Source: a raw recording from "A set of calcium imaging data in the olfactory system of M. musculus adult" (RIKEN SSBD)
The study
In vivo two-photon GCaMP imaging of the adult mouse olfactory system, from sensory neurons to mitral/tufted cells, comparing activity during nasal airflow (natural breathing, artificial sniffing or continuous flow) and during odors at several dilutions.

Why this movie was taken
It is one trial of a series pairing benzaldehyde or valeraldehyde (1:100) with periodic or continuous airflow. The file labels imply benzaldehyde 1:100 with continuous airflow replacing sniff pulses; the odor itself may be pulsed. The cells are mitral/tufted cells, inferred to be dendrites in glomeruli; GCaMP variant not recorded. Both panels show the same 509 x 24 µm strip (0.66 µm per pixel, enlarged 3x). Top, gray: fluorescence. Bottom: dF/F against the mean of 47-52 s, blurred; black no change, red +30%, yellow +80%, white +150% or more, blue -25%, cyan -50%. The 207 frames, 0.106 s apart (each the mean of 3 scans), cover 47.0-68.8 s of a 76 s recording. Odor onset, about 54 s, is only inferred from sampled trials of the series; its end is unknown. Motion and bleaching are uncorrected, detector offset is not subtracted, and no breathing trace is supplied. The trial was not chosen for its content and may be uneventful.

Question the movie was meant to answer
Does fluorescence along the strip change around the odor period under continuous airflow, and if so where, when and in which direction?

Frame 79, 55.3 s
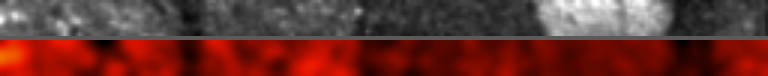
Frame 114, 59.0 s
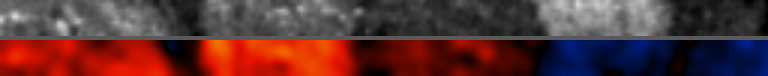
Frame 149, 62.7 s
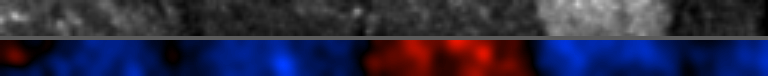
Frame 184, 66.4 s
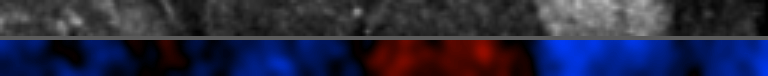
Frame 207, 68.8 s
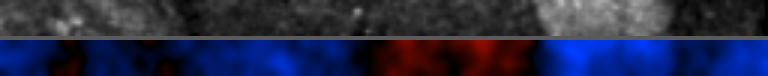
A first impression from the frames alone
One glomerulus grows during the pulse train and stays active for seconds after its neighbours stop. Frames: its peaks stay near +14% until 57.6 s, roughly double from 58.1 s and reach about +36% at 60.7 s. It then stays raised with irregular swells (about +28% near 63 s) and decays to about +8% at 68.8 s, while the punctate end and its neighbour stop and fall below baseline. Its borders stay fixed and sharp, so tissue movement is unlikely. The notes report the same behaviour in the other continuous-airflow benzaldehyde trial and not in the valeraldehyde trials. Established: glomerular activity can outlast an odor. Inference: growth during the train plus an after-response suggests build-up of slow excitation, release from inhibition as stronger glomeruli adapt, or receptor neurons that clear benzaldehyde slowly. The growth runs opposite to the shrinking punctate end, which makes disinhibition attractive, but accumulation of odor at a low-affinity receptor would look alike.

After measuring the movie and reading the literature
One glomerulus builds up and outlasts its odor
In one strip of mouse olfactory bulb, the output-cell calcium signal of a single glomerulus climbed from the second to the tenth benzaldehyde pulse and stayed raised for seconds after the train in 3 of 3 trials, and in none of 3 valeraldehyde trials; the cause is untested.

What was not tested comes first: no sensory-terminal image, odor trace, dilution series or second animal was available for this glomerulus, and the benzaldehyde trials all carry lower file numbers than the valeraldehyde trials. The cause is therefore open, and odor is confounded with order.

What is seen is sound. In the main trial the third compartment (G3) answers the first benzaldehyde pulse at 22%, the next four at 14-15%, then climbs to about 33% and reaches 37% just after the train. Three neighbours weaken over the same pulses. Afterwards G3 stays at +19% for three seconds and falls to about +8%, while the neighbours are below baseline. The first reader missed the larger first response. Lateral shifts are about 0.2 µm at most, all thirds of G3 agree, and averaging, blur or baseline choice could not readily raise G3 while its neighbours fall. Absolute percentages depend on the display.

Growth from pulse 2 to 10 and a raised signal after the train occur in 3 of 3 benzaldehyde trials and 0 of 3 valeraldehyde trials. The trials differ in detail. Only in the main trial does the late peak exceed the first. In the periodic-airflow trial (131) the signal falls slightly below baseline, recovers, and after odor keeps rising instead of decaying. There the response to air pulses grows from 5.6 to 13.2 (visible). G2 peaks also grow in that trial, and G4 keeps a small tail in trial 128, so neither feature is wholly confined to G3.

My preferred account (about 40%, inferred) is a glomerulus over-driven by strong benzaldehyde, through inhibition or saturated receptor neurons, that recovers while residual odor keeps driving it. Airflow locking after odor favours continuing sensory drive, but rests on one trial. A large first peak does not prove sensitivity, because G3 shows one with valeraldehyde too. Disinhibition (about 25%) fits the opposite trends and the small step at train end, but not the eight-second rise in 131. Bulb-only after-activity and odor accumulation remain possible.

The probable source, Iwata et al. 2017, could not be opened, so its Fig 8 or S8 may plot this. Among papers opened, PMC8474650 is nearest: a minority of output glomeruli have on and off responses. Post-odor activity lasting seconds (PMC13066794) and weaker responses of sensitive glomeruli at high concentration (PMC11908152) are also in print. What is left as new is the combination in one glomerulus, and the larger response to plain air in a single trial.

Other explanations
1. Release from lateral inhibition in the bulb without residual odor, about 25%. For: opposite trends in G3 and G1, G2, G4 in 129 and 128; in 129 G3 steps up as the train ends (minima 12 to 19%, maximum 37%), as a rebound would. Against: in 131 G3 keeps rising about 8 s after odor while G1 shows no matching change; correlated opposite trends do not show cause.
2. Bulbar after-activity without continuing sensory input, about 15%. For: post-odor afterimages are in print (PMC13066794); an unexplained fluctuation near 1.4-1.5 Hz remains in G3 of 129 after odor (amplitude 3.5, 2.7). Against: published OFF glomeruli tend to be suppressed during odor, while G3 is excited in the two continuous-flow trials; airflow locking in 131.
3. Accumulation of odor at a low-affinity receptor, about 10%. For: growth and slow decay. Against: first pulse larger than pulses 2-5 in 3 of 3, unless that first peak is a general onset response (it also occurs with valeraldehyde).
4. Order or state drift rather than odor, about 5%: G3 resting brightness and airflow modulation differ between trials (gray F0 0.08-0.15; pre-odor amplitude 5.6 in 131, 1.6 in 135).
5. Movement, scatter or display, under 5%.

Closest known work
Nearest opened: PMC8474650 (passages): two-photon imaging of mitral/tufted glomeruli with repeated odor. Most adapt; 28/500 glomerular measurements have both on and off responses, 2/500 off only, 18/500 slow rises that turn to suppression. Same: mouse, output glomeruli, a minority with off dynamics. Different: no growth across 0.6 s pulses in the passages read, no airflow comparison.
PMC13066794 (passages): activity persisting seconds after odor in mouse mitral/tufted dendrites, mostly inverted relative to the odor response. Different: here the after-active glomerulus is also excited during odor in 128 and 129.
PMC11908152 (passages): non-monotonic concentration responses in sensitive mitral/tufted glomeruli, benzaldehyde among the odors; after-responses not covered in passages read.
PMC3578271 (passages): offset cells around glomeruli, a different cell class.
Not openable: Lecoq 2009 (PMC6666444); Patterson 2013 (PMC3761593 tried from memory).
Left as new: one glomerulus combining growth over pulses with an after-response to one of two odors, and a larger response to plain air afterwards (one trial).

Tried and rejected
Lateral drift (at most 0.3 displayed px, about 0.2 µm). A hot spot within G3 (three equal thirds). Gray-panel amplitudes (inflated relative to colour). A 0.6 s rhythm persisting after the train in 129 and 128 (amplitude 1.5 and 0.6 at 1.67 Hz, 61.6-65.2 s). Phase as proof that G3 is independent of G4 (gap is less than one frame). First-pulse size as a mark of benzaldehyde sensitivity (also seen with valeraldehyde). One registration script failed and was rerun as a check. The last search was refused.

